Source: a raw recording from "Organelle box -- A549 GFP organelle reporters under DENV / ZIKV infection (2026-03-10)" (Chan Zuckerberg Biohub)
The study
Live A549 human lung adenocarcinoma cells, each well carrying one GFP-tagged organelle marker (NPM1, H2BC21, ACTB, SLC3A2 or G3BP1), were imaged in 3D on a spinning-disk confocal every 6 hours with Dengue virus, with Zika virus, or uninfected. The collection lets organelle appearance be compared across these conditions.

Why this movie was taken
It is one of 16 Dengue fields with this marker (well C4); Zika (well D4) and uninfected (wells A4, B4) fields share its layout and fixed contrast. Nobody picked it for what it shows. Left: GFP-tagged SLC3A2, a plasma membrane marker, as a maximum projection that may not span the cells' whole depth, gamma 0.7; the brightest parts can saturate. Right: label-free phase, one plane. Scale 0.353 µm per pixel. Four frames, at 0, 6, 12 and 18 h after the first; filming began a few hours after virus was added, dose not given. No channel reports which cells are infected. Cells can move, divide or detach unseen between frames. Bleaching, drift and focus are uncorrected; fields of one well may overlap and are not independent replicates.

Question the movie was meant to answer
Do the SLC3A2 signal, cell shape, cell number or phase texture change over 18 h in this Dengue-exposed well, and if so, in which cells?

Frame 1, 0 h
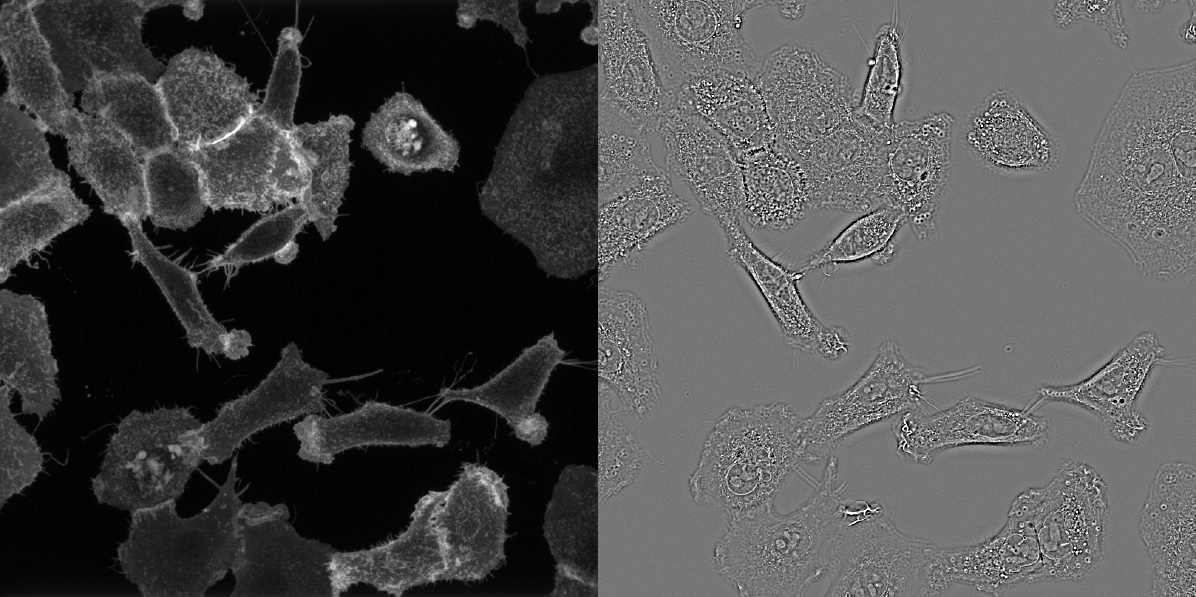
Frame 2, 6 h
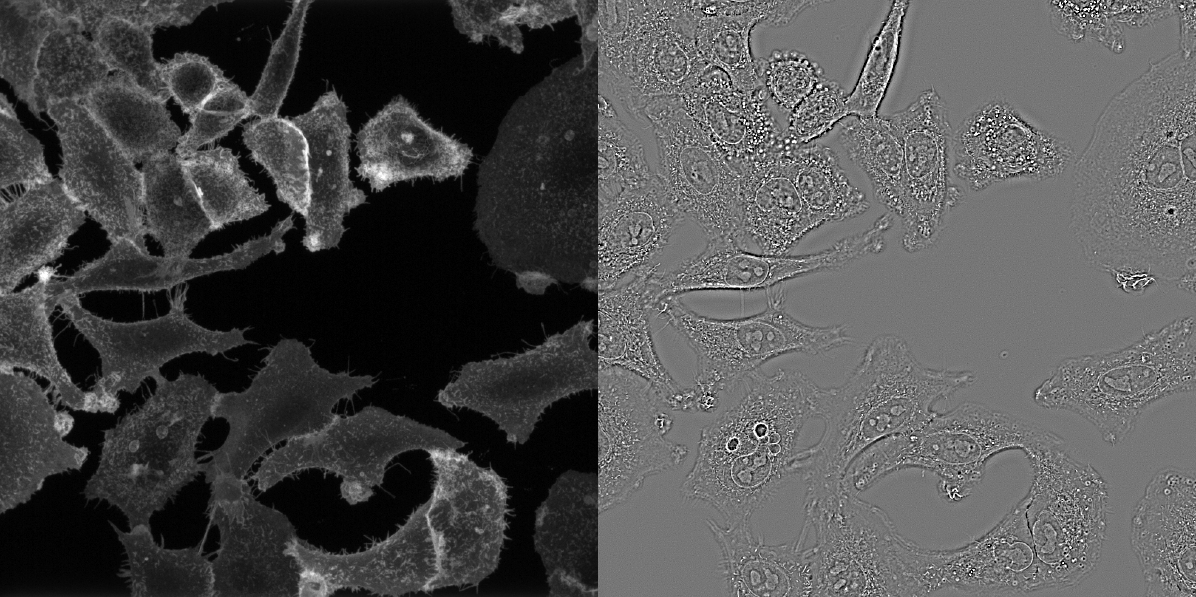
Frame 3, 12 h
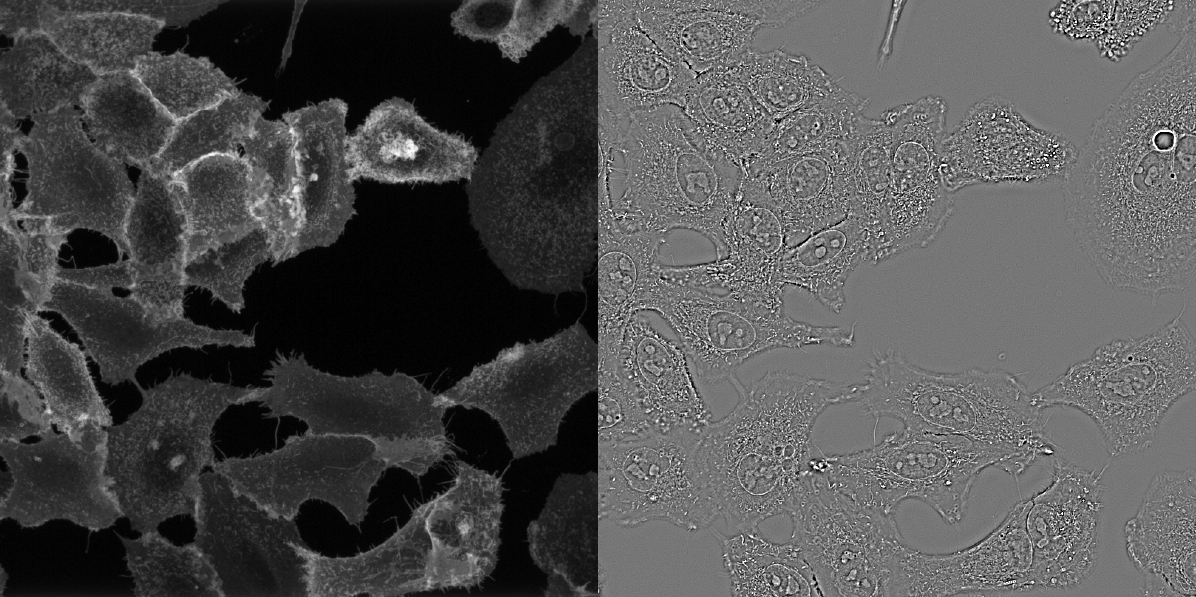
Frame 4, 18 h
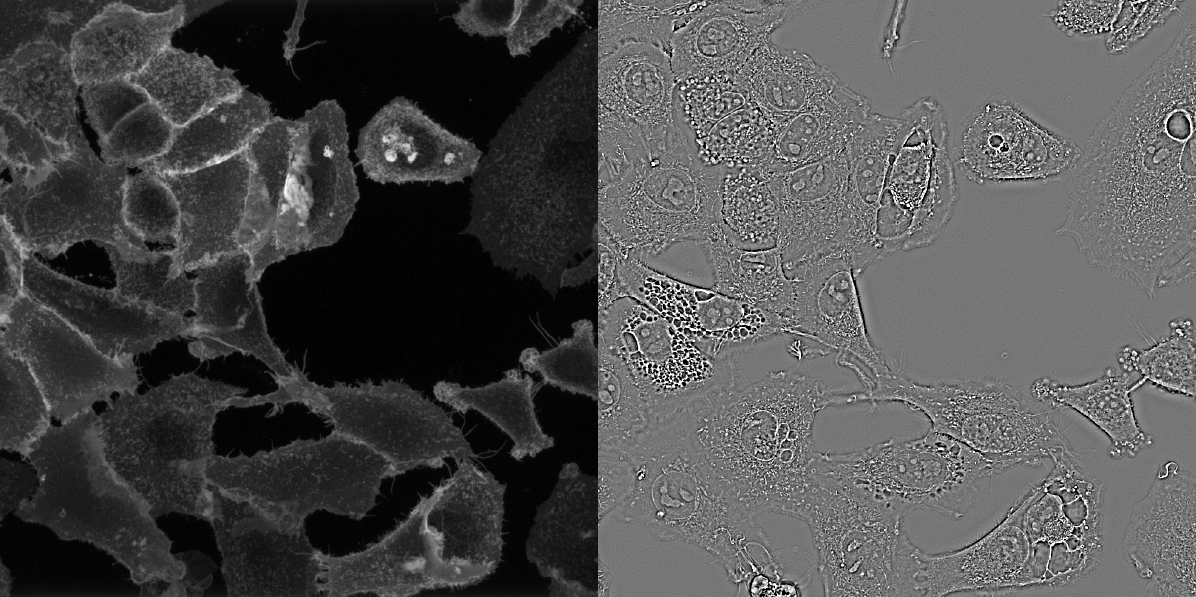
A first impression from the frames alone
A compact granular body between clear spaces coincides with an unusually bright folded SLC3A2 patch. At 12 h this border carries a beaded SLC3A2-bright strip. At 18 h the signal is gathered into a dense folded patch beside or over a spindle-shaped granular body flanked by clear spaces in phase. The notes favoured the cell's own nucleus hemmed in by vacuoles, but concentrated surface membrane there keeps alive cell-in-cell invasion, a collapsed neighbour, or one cell squeezed over another.

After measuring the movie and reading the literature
Clear spaces hem in a cell's own nucleus
In a dengue-exposed well, one cell's own nucleus and nearby cytoplasm were probably hemmed in by large clear vacuoles beside an already bright border with its neighbour, which is more likely a known kind of vacuolation than one cell entering another.

Three tests would settle this and cannot be run here: the z-stack for a closed membrane, a nuclear dye, and organelle markers. Two substitutes for the first were tried on the projection and failed to discriminate: a separate round cell scored only 2 of 8 ridge sectors, below the body's 3 of 8. Membrane closure therefore decides nothing.

What is seen is real. At the right of the upper island one cell border, beaded and SLC3A2-bright at 12 h, becomes a folded bright patch at 18 h beside a tapered granular body with clear spaces around it. The panels are registered to a pixel.

The body is best read as the right-hand cell's own centre. Its nucleus was there at 12 h: 91% of that outline falls within the body, 89% after an approximate shift. Nucleolus-like lumps are visible and no third nucleus is seen. The granular cytoplasm maps less neatly. The patch lies over the body for only a quarter of its area. The strip was already bright at 6 h and its strongest signal is flat (520, 530, 521), although a threshold scaled to the cell median rises from 656 to 787. A moderate gain is therefore not excluded.

The same layout, a body between polygonal clear spaces, occurs in one other cell here and, in one Zika field, in two cells at 12 h and one at 18 h. Of these five, three have a bright junction and two a folded patch; the two 12 h Zika cells have neither. Vacuoles and patch thus need not go together, and bright folds also occur without virus.

By eye, vacuoles of this form appeared in 2 of 4 virus-exposed fields and 0 of 2 uninfected ones. That is suggestive only: the reading was not blinded, fields in a well are not independent, and the automatic detector also fired in uninfected frames. Infection as cause is inferred, and vacuole origin is untested.

The maximum projection could stack separate membranes into one apparent patch, and the single phase plane could hide a thin overlying cell; neither readily makes the sharp clear spaces. Six-hour gaps hide how they formed.

The nearest paper opened is a review of Zika and the ER reporting ER-derived vacuoles; Zika-infected myoblasts show similar vacuolation, and another virus makes endo-lysosomal ones. The record reports nothing like it and no paper was found. It is a new case of a known kind and of modest interest.

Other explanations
1. A cell squeezed over or under another, or a collapsed neighbour: about 9%. For: part of the patch lies over the body; overlap at the junction is likely. Against: the 12 h pair is accounted for by two bodies at 18 h. A thin overlapping cell cannot be excluded from a projection.
2. Cell-in-cell invasion: about 5%. For: compact body in clear spaces, bright membrane on one side; a closed rim is not excluded by checks or 37. Against: no third nucleus seen, left nucleus oval and in place, 12 h nucleus within the body; entosis is described with a crescent host nucleus.
3. Fluid trapped at the junction: about 4%. For: the left slit follows the border. Against: the top space and right slit lie away from it.
4. Optical or reconstruction artefact as the sole cause: about 2%. Against: registration holds and neighbours in the frame are ordinary.
Cause of the vacuoles, if vacuoles: generic stress, macropinocytosis or light damage instead of virus, about 45%.

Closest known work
PMC6971992 (passages read), the nearest: a review citing Monel et al. 2017 (PMC5470047, not opened) for extensive ER-derived vacuoles and paraptosis-like death in Zika-infected cells. Same: large vacuoles after flavivirus. Differs: Zika, vacuole origin tested, no SLC3A2. Left as new: only the cell-level layout beside an SLC3A2-bright junction in a dengue-exposed A549 field.
PMC7508361 (passages read): Zika-infected human myoblasts with paraptosis-like vacuolation; other cell and virus.
PMC8121593 (abstract only): dengue vacuolates monocytic phagocytes in blood culture.
PMC11581322 (passages read): transient endo-lysosomal vacuoles with BK polyomavirus, so ER origin cannot be assumed.
PMC9267113 (abstract only): drug-induced macropinosome-derived vacuoles in A549.
PMC10907354 (passage read): entosis features.

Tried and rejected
Ring closure and ridge excess: neither separates the body from separate compact cells, so my earlier use of a missing free-side ridge as evidence is withdrawn.
Automatic vacuole detector: not specific. It found 1-5 regions in 6 of 8 uninfected frames (smooth nuclei are a likely source), with closure and contrast like the true 12 h Zika vacuole (contrast 65), and it missed most known vacuoles. Only regions with contrast above 80 (2 in the main movie and 1 in Zika at 18 h; 0 in 8 uninfected frames) separate, but that cut was chosen afterwards.
Bright-patch count: merges bright whole cells with patches; uninfected frames reach 4704 px against 760 px here.
High-contrast phase fraction: 7.6% here at 18 h, but 6.7% in an uninfected frame.

